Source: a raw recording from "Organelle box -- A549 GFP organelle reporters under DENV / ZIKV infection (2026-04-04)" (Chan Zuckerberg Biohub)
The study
Live A549 human lung adenocarcinoma cells, each well carrying one GFP-tagged organelle marker, were imaged in 3D every 6 h on a spinning-disk confocal, uninfected or infected with Dengue or Zika virus. The collection allows organelle reporters and label-free cell appearance to be compared across these conditions. For this marker there is one well per condition, with 9 fields each; fields of one well may overlap and are not independent replicates.

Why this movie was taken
It is one field of the uninfected control well (D1); no virus was added. Left panel: GFP-tagged EDC4, a marker for P-bodies, as the archive's maximum projection, which may not span the full cell depth; gamma 0.7, fixed contrast, and the brightest parts can saturate. Right panel: label-free phase of the same field, one plane, reconstructed from brightfield. Scale 0.352 µm per pixel. There are only 5 frames, at 0, 6, 12, 18 and 24 h after the first frame, so cells can move, divide or detach unseen between them. No correction for bleaching, drift or focus was added. The field was not chosen for what it shows and may be uneventful.

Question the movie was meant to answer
Without infection, how are the EDC4 reporter signal and the cells' number, shape and position distributed, and do they change over 24 h?

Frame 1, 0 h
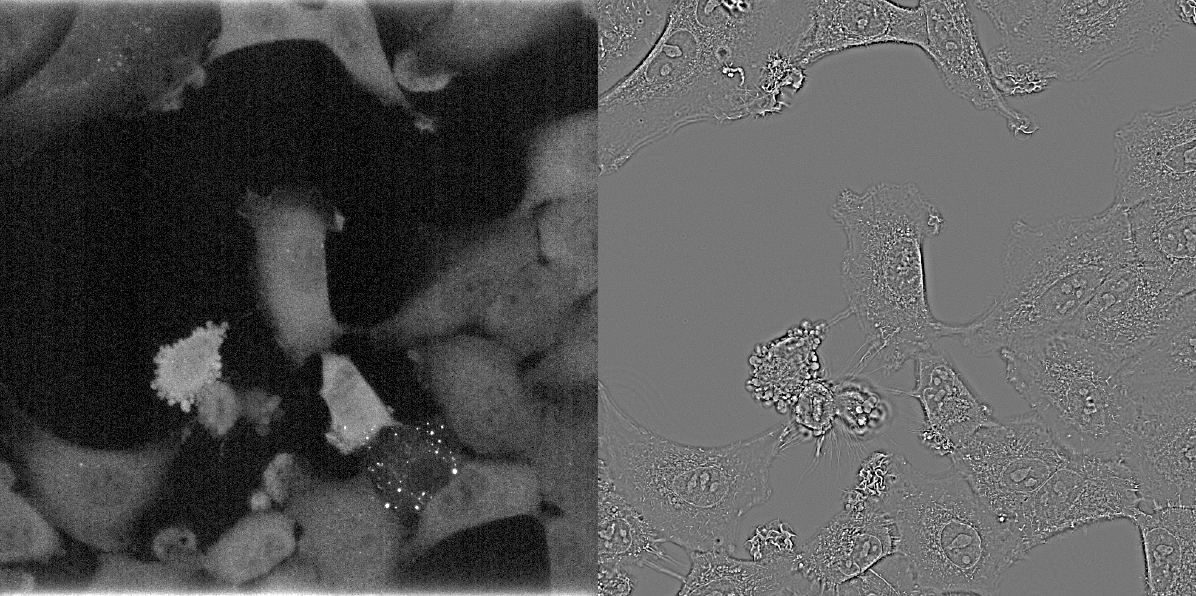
These A549 cells, an epithelial line from a lung adenocarcinoma, carry GFP-tagged EDC4, a scaffold that links the mRNA decapping enzyme DCP2 to its activator DCP1. In other work, EDC4 gathers with decapping factors, the helicase DDX6 and untranslated mRNAs into P-bodies, condensates that exchange components with the cytosol. Flaviviruses can disturb P-bodies [PMC6513825], so this virus-free well shows how much the reporter and the cells vary by themselves over 24 h.

The culture is subconfluent, and its EDC4 signal differs strongly between cells. Only one cell in the lower cluster holds many bright foci, over a dim cytoplasm, as expected if most of its EDC4 is condensed. Most neighbours show a diffuse haze with few or faint foci, so they may express little tagged protein; some of that haze could be autofluorescence.

The culture is also dividing. One of three rounded cells beside the gap is probably in metaphase: a narrow bar about 8 µm long, dark in the reporter as expected for a chromosome plate, crosses its middle, and retraction fibres still anchor the group. Its reporter is diffuse; in other cells P-bodies disperse at mitosis [PMC3534667], though hazy cells here lack foci anyway. The cell touching it is contracted, bright and covered in blebs, and the third is blebbed too. Blebbing may mean apoptosis, but also contractility around division, and one frame cannot decide. Most other cells are flat, with clear nuclei and nucleoli. An elongated cell, with one visible nucleus, pushes a thin, ruffled lamella into the gap while its rear tapers toward neighbours, suggesting migration.

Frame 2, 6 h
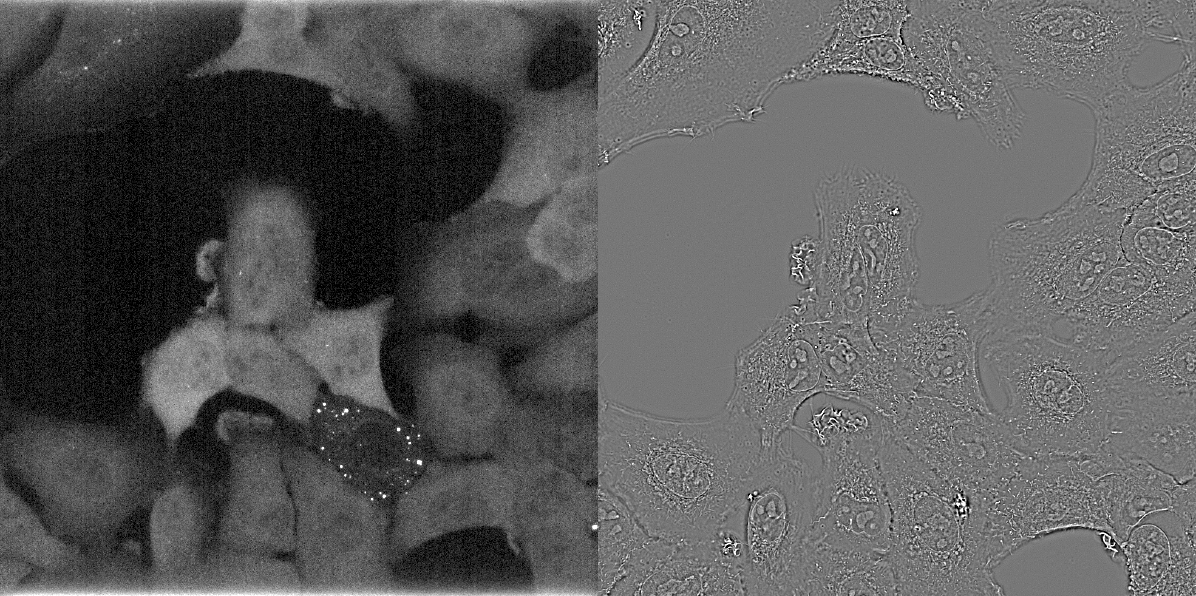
The culture is reorganising by cell spreading, movement and probably completed division, while the P-body-rich cell keeps its condensed state. It still holds many bright EDC4 foci around a dark nucleus, so P-bodies persist as a population, although six hours is too long to say whether individual foci survived or reformed.

All three rounded cells are gone, and flat cells with clear nuclei now occupy nearby ground, joined beneath the elongated cell. The metaphase-like cell has therefore probably divided or respread. One of the new flat cells matches the blebbed cell in reporter brightness, which weakens the apoptosis reading: it may have respread there, although the blebbed cell could also have detached as neighbours moved in. Debris clumps remain beside the group.

The front of the elongated cell has advanced only about 4 µm, but its body now shows two nuclei side by side where one was visible before, and its rear has broadened against the new cells. A second cell, perhaps a daughter from the rounded group, has probably joined it; its own division is the alternative. Cells at the upper right have joined up along the gap, which remains open.

The haze in neighbouring cells covers the nucleus, sparing nucleoli, and exceeds that of the foci-rich cell's cytoplasm. It is therefore uncertain how much of it reports EDC4.

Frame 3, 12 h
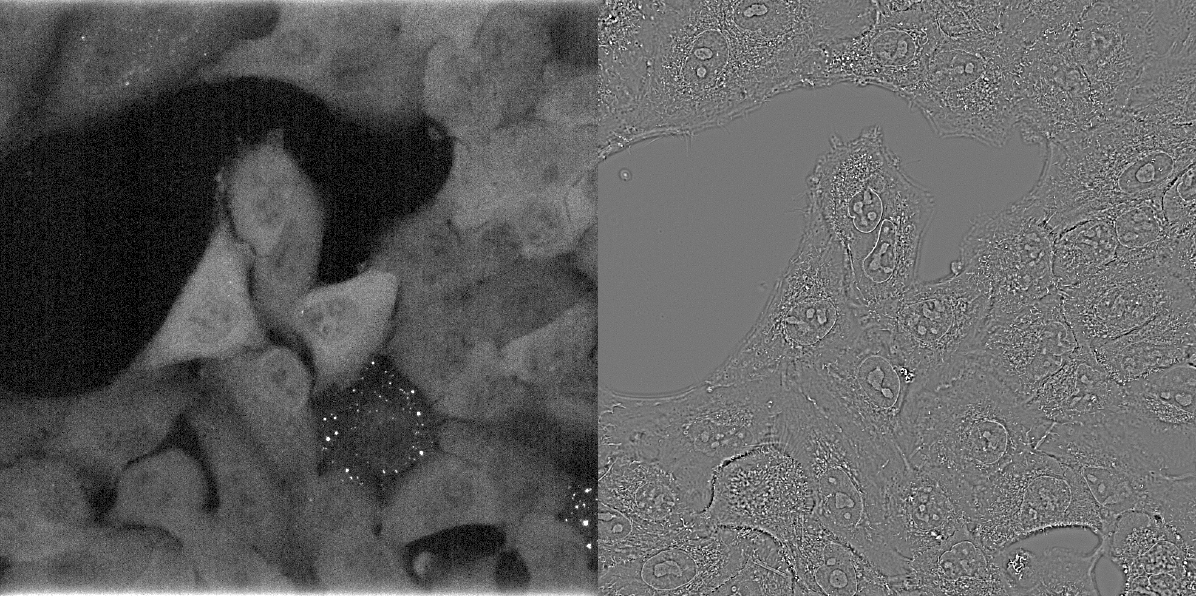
The epithelial cells keep spreading and packing together, so the sheet closes in on its gap from the right and below, and the spaces around the debris in the lower group have largely filled. Probably lamellipodial crawling drives this, with cell growth perhaps contributing; no clear mitotic figure is evident in this frame.

The elongated body is now better resolved as a pair of cells: its two nuclei lie one behind the other, with a boundary between bodies of different brightness. Both nuclei were present at 6 h, so this interval shows separation or sliding rather than a new division. The leading cell has pushed about 15 µm further into the gap, with a narrower, spiky front.

The P-body-rich cell keeps its EDC4 foci, about as many bright ones and as widely spread around the nucleus as at 6 h. A second foci-rich cell appears at the right edge, where one focus was visible before, so it probably moved into view rather than newly forming P-bodies. The hazy neighbours still show few foci, so the split between the two cell types persists without virus.

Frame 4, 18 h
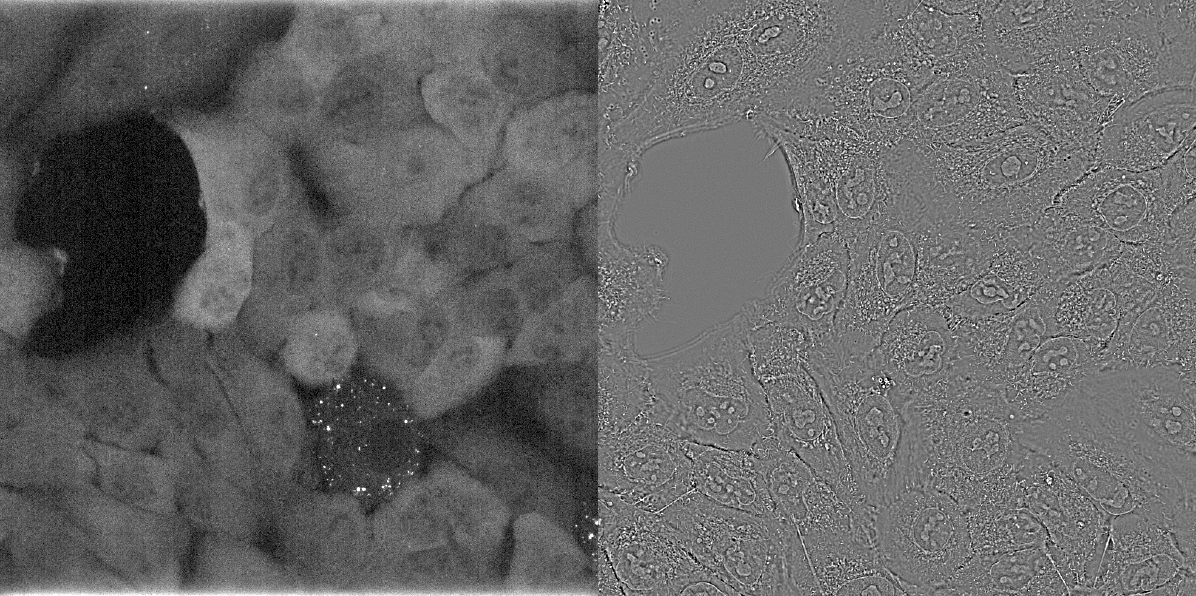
Collective spreading has now closed most of the gap. The sheet from the right and above has met the cells that projected into it, turning a broad cleft into a single hole about 60 by 80 µm, and the debris-containing pocket lower down is covered too. A dim slit remains in the reporter where the fronts met, but the phase shows cell material across it, probably thin lamellae. The leading pair's nuclei are now clearly apart, supporting two cells, and the front one has spread along the rim. From the opposite, left side a bright cell has newly entered the gap behind a ruffled, spiky margin, so closure now proceeds from both sides. The smooth, concave edge elsewhere suggests tension along the margin, perhaps from an actomyosin cable added to crawling, though actin is unlabelled. More cells fill the field, but immigration cannot be separated from unseen divisions.

The bright cell above the P-body-rich one has become compact and rounded. It still has an interphase-like nucleus with nucleoli and a single focus, so crowding is a more likely reason than mitosis. The P-body-rich cell stays put and keeps its many EDC4 foci, so neither crowding nor neighbour movement visibly dissolves its P-bodies. Hazy neighbours still show few foci.

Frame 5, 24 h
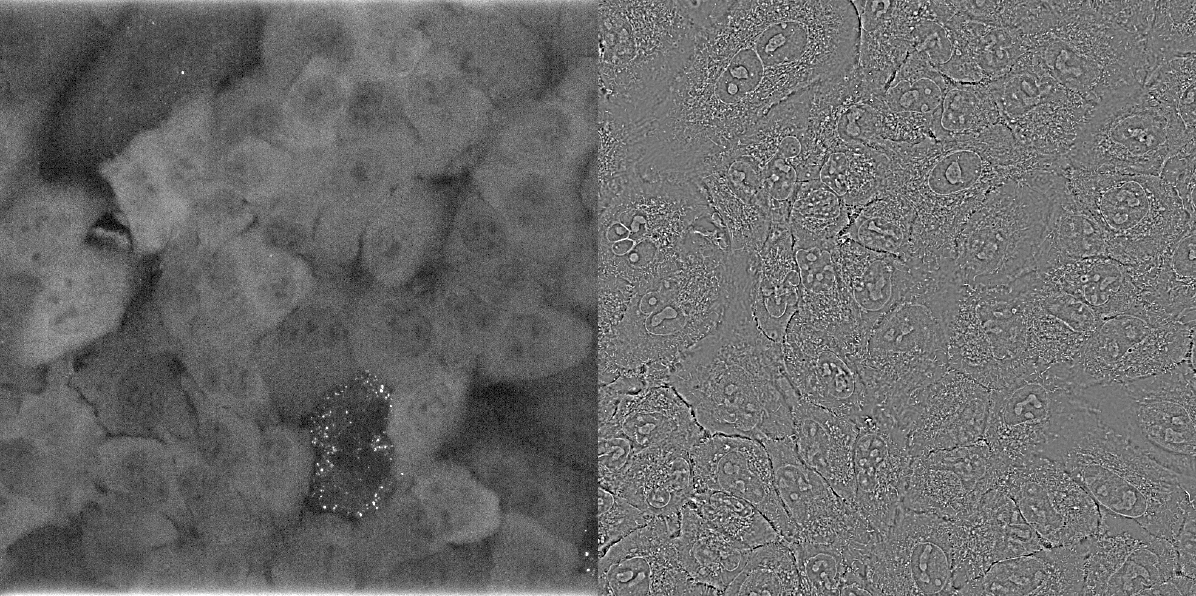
The epithelial sheet has closed its gap almost completely. Bright cells from the left, one of which was already at the rim, have spread to meet the opposing front, whose pointed cell now reaches into the former space. One small, reporter-dark triangle remains at the meeting point, crossed by a streak that is probably a ruffle or overlapping lamella. Crawling from both sides fits this picture, but the six-hour step cannot exclude a contribution from margin tension.

The nuclei show that these tumour cells divide, not always cleanly. In the incoming bright cells the nucleus is split into several unequal, smooth-rimmed compartments, probably micronuclei or lobes left by faulty chromosome segregation. On the opposite side of the closed gap one nucleus is filled with coarse grains and lacks distinct nucleoli, possibly prophase.

The rounded, compacted cell above the P-body-rich one is gone from its place. A flat cell with a single focus lies toward the closed gap and may be the same cell respread, though one focus is weak evidence of identity.

The P-body-rich cell is narrower between its neighbours, and many EDC4 foci flank its dark nucleus, so its condensates persist as a population through confluence. Hazy cells still show few foci. Over 24 h without virus, cell packing therefore changed far more than the reporter pattern did, with the strongest focal signal confined to rare cells.

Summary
EDC4 scaffolds the mRNA decapping machinery, and in other work it gathers in P-bodies, condensates that exchange components with the cytosol. These uninfected A549 cells form an epithelial sheet that fills open ground by spreading and crawling, probably helped by division. At 0 h the culture was subconfluent; beside a broad gap sat three rounded cells, one probably in metaphase and one covered in blebs. By 6 h flat cells occupied nearby ground and the elongated cell at the gap showed two nuclei instead of one; the blebbing cell's fate is unknown. By 12 h the sheet advanced from the right and below, and the elongated body looked like two cells. By 18 h a smaller lower-right gap was closed, the main gap was a hole about 60 by 80 µm, and a cell had entered it from the left. By 24 h opposing fronts had met, leaving a tiny reporter-dark triangle. Throughout, one cell kept many EDC4 foci over a dim cytoplasm while most neighbours stayed hazy with few foci. P-bodies thus persisted as a population, but individual foci cannot be followed at 6 h intervals.

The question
The movie answers partly. Shape, position and crowding clearly changed: separated, spread cells at 0 h became a nearly confluent sheet at 24 h. Open ground fell from about 14,000 µm² to 10,000, 7,000 and 2,800 µm² and then almost none, a fairly steady 3,000 to 4,000 µm² per interval. More nuclei occupy the field at the end. The metaphase-like cell at 0 h shows the culture was proliferating, but no division was followed to its daughters, so its share cannot be separated from immigration. The reporter was unevenly distributed in all five frames: many foci in one central cell, and in another at the right edge seen best at 12 h. The central cell held about 23 to 34 bright foci in every frame, with no clear loss. Small intensity changes cannot be judged, because cell thickness, focus, bleaching and autofluorescence are uncontrolled, and one field gives no estimate of variation between wells.

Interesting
1. The foci-rich cell has a dimmer cytoplasm than its hazy neighbours in every frame. Most of its EDC4 may be condensed, or the haze may be autofluorescence or mislocalised tag in a mixed population. The contrast is clear, its cause is not. Imaging untagged cells and staining for EDC4 and DDX6 would separate these.

2. At 0 h a bright, blebbing cell touches a metaphase-like cell and a third rounded one; by 6 h all three are gone and flat cells lie nearby, one as bright as the blebbing cell. It may have respread rather than died, and the mitotic cell has probably divided. Confidence is fairly high for the metaphase, low for the blebbing cell's fate; imaging every few minutes with a caspase reporter and a histone marker would decide.

3. A large, dim cell at the upper left shows two nuclei close together from 12 to 24 h, and part of the second is probably already visible at the field edge at 0 h. It could be binucleate from before the movie, perhaps after failed cytokinesis. At 24 h the cells entering from the left have nuclei split into several compartments, which would also fit faulty division. The large cell's faint foci seem to dwindle from 0 h on, perhaps through focal drift. Confidence is low to moderate for two nuclei in one cell, low for focus loss. A membrane dye and full z-stacks would test both.

